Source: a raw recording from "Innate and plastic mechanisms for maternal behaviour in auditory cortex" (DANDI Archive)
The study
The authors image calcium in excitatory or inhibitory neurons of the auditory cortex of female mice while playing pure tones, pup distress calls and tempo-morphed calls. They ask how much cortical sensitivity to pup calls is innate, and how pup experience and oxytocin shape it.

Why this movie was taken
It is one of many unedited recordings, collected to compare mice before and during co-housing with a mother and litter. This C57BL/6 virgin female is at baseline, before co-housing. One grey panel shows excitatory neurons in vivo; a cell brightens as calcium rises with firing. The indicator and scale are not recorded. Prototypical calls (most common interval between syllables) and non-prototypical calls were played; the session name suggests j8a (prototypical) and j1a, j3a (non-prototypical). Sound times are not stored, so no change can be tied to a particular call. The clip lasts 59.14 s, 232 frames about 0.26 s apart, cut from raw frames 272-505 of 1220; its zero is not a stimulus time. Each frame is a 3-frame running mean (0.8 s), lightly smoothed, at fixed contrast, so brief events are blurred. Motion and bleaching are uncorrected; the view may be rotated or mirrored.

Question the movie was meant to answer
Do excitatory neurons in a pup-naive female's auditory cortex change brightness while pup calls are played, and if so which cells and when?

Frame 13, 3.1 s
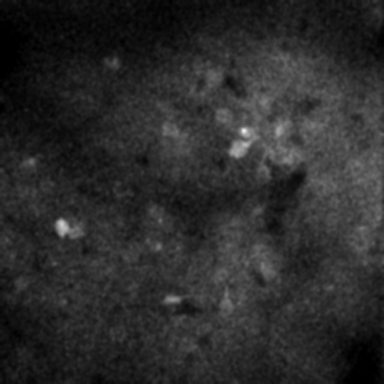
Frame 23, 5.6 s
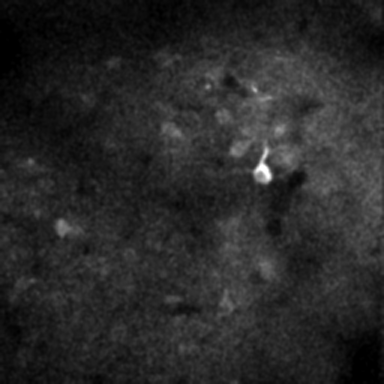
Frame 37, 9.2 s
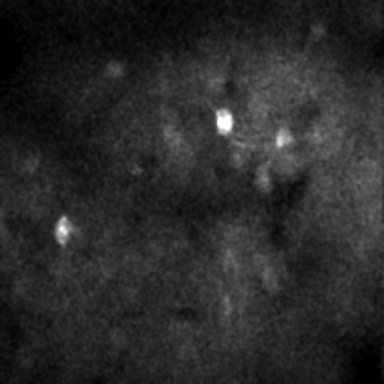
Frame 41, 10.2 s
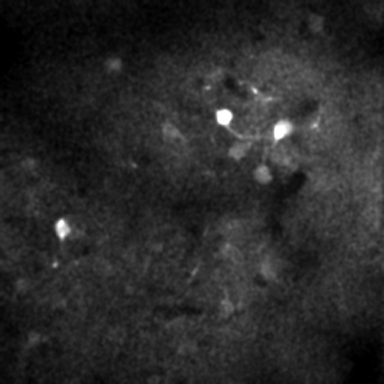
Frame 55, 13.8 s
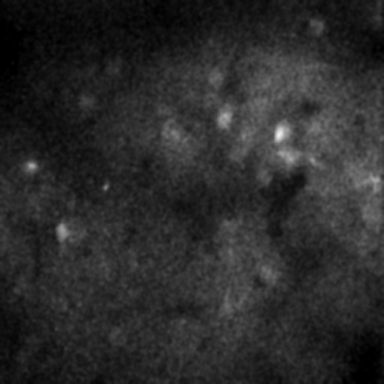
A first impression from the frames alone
A small structure brightens about every 10.2 s through the clip while the soma beside it does not follow. Seen: the spot is raised at 3.1-3.3, 13.3, 23.6, 33.8 and 54.0-56.6 s, and weakly near 44 s. The pale-centred soma beside it has its own time course; it is brightest at 25.3-26.9 s, when the spot is lost. My summary says a second baseline recording keeps the same period and place in the raw frame count, which points to a trial clock rather than a free biological rhythm. Inference: this could be a sound-driven small soma or dendrite, or a structure carried into focus by a timed movement. It is the best candidate here for a call response in a pup-naive female, but sound times are missing.

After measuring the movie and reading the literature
One small cell follows the sound-trial clock
In the auditory cortex of a female mouse that had never met pups, one small cell profile lights up about every ten seconds, most likely because a pup call is played once per cycle, while the cell beside it keeps its own rhythm.

The cause cannot be tested here: sound times, blank trials, a calcium-insensitive channel and a z-stack are all missing. What can be shown is a small profile, in the auditory cortex of a female mouse that had never met pups, that brightens on a fixed beat while the pale-centred neuron it touches does not.

After motion registration it rises in 5 of 6 cycles, at 3.1, 13.1, 23.6, 34.0 and 54.8 s; the expected event near 44 s is barely above background. The best period is 40.0 raw frames (10.24 s), matched by none of 5000 surrogates, and it survives correction for searching the whole field. The soma shows no such period (p = 0.62) and does not follow the spot, r = -0.11.

The beat belongs to the experiment. The same profile responds in 4 of 5 full cycles of this mouse's other baseline recording, with the same period and phase; the folded responses correlate at 0.96 with no lag adjustment. Cells with this clock occur in 4 of 6 movies, from 2 of 4 mice. They are absent from two movies in which calls were also played, so such cells are not universal. Recording lengths equal 30 and 50 cycles plus 20 frames. One sound per cycle is the natural inference.

Movement into focus fits poorly. Static structures change by at most 0.023 log units at the response phase, against 0.56 for the spot, and shifts are not locked in this field. One of the two misses coincides with blur; the other does not. Averaging three frames blurs the events but cannot make the period, and the excerpt shows only six of about thirty cycles. The profile is half a soma wide, probably the cap of a cell slightly out of plane; a dendrite of an unseen neuron remains possible.

The misses may carry information. In 3 of 3 testable recordings (17 trials, two mice) the weakest responses share one slot of a three-trial rotation (p = 0.0009), with no effect for rotations of 2, 4 or 5. No recording is significant alone, one other locked cell lacks the effect, and the pattern was found after looking. It is a lead only.

The source abstract already reports sensitivity to calls in naive virgins (paper not openable). The nearest opened paper shows pup-call-driven neurons beside undriven neighbours, and sparse, mixed sound responses are established; one preprint states that naive virgins lack time-locked responses. The observation is sound, the sound-driven reading is the best supported, and novelty is low.

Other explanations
1. Trial-locked focus or tissue movement (about 3%). Against: static structures change by 0.023 log units or less, the spot by 0.56-0.72; shifts are unlocked in this field, p = 0.20-0.98; sharpness on response trials z -0.6 to +0.3. For: the miss at raw 680 of rec_15981094 is blurred (z -1.4) and may be movement; the miss at 440 is not (z -0.4). In rec_15981117 registration quality was locked (p = 0.012, one of 18 such tests), so its cells are weaker evidence.
2. A spontaneous rhythm of about 10 s (about 1-2%). Against: phase kept on raw frame count across two recordings and shared with another mouse.
3. Part of the pale soma or a visible neighbour (about 3%). Against: r = -0.18 to 0.25 in the main clip. For: in rec_15981094 the cell at 290, 151 correlates at 0.69, but it lies about 45 px away and is not co-active in the main clip (0.25). A dendrite of an unseen cell is not excluded and would not change the trial locking.
4. Scanner, display or processing artefact (about 1%). The 3-frame running mean and smoothing broaden events and shift apparent onset by about a frame, but cannot create a 40-frame period in one small profile; the excerpt covers only 6 of about 30 cycles, so reliability over the session is unknown. Saturation is negligible.
5. A response to another cue at trial onset, such as apparatus noise (about 8%). Untestable without sound times or blanks.

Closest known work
Nearest opened paper: PMC5830453 (passages read). A1 neurons that respond strongly to pup calls lie beside neighbours that do not. Same: call-driven cell next to an undriven one. Differs: patch recordings, mainly wriggling calls; in naive mice, cells tagged with ultrasonic calls did not respond significantly more than controls. What is left as new: only this particular cell and its trial clock.
- PMC7677212 (source; not openable; abstract): same data, population result.
- PMC7459331 (passages read): sparse, trial-reliable two-photon responses in A1. Differs: trained sounds, largely absent before training.
- PMC2214813 (passages read): under 5% of auditory cortex neurons are well driven at any instant, with heterogeneous patterns. Differs: rat, no pup calls.
- PMC11538960 (passages read): single-cell two-photon responses to ultrasonic syllables. Differs: young anaesthetised mice, male syllables.
- PMC13321355 (passages read): states that naive virgins do not show time-locked pup-call activity in left A1. This speaks against the sound reading if taken strictly.
- PMC8387235 (passages read): cortical responses to pup calls rise during co-housing. Differs: no single-cell imaging.

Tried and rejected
- Opened five other movies as controls and replicates.
- A library registration routine failed on an unsupported option; replaced by windowed cross-correlation.
- Tried to match the spot with the call-locked soma at 258, 126 in rec_15981107. Vessel alignment predicts about 249, 120, but the peak is broad (0.69 against 0.61) and depth differs, so identity is not claimed.
- Other periods, neighbours and whole-field surrogates used as negative comparisons.
- Rotations of 2, 4 and 5 trials show no effect. Rec_15981107 cannot be tested for a rotation with five trials.
- Four literature searches found no open copy of the source paper.

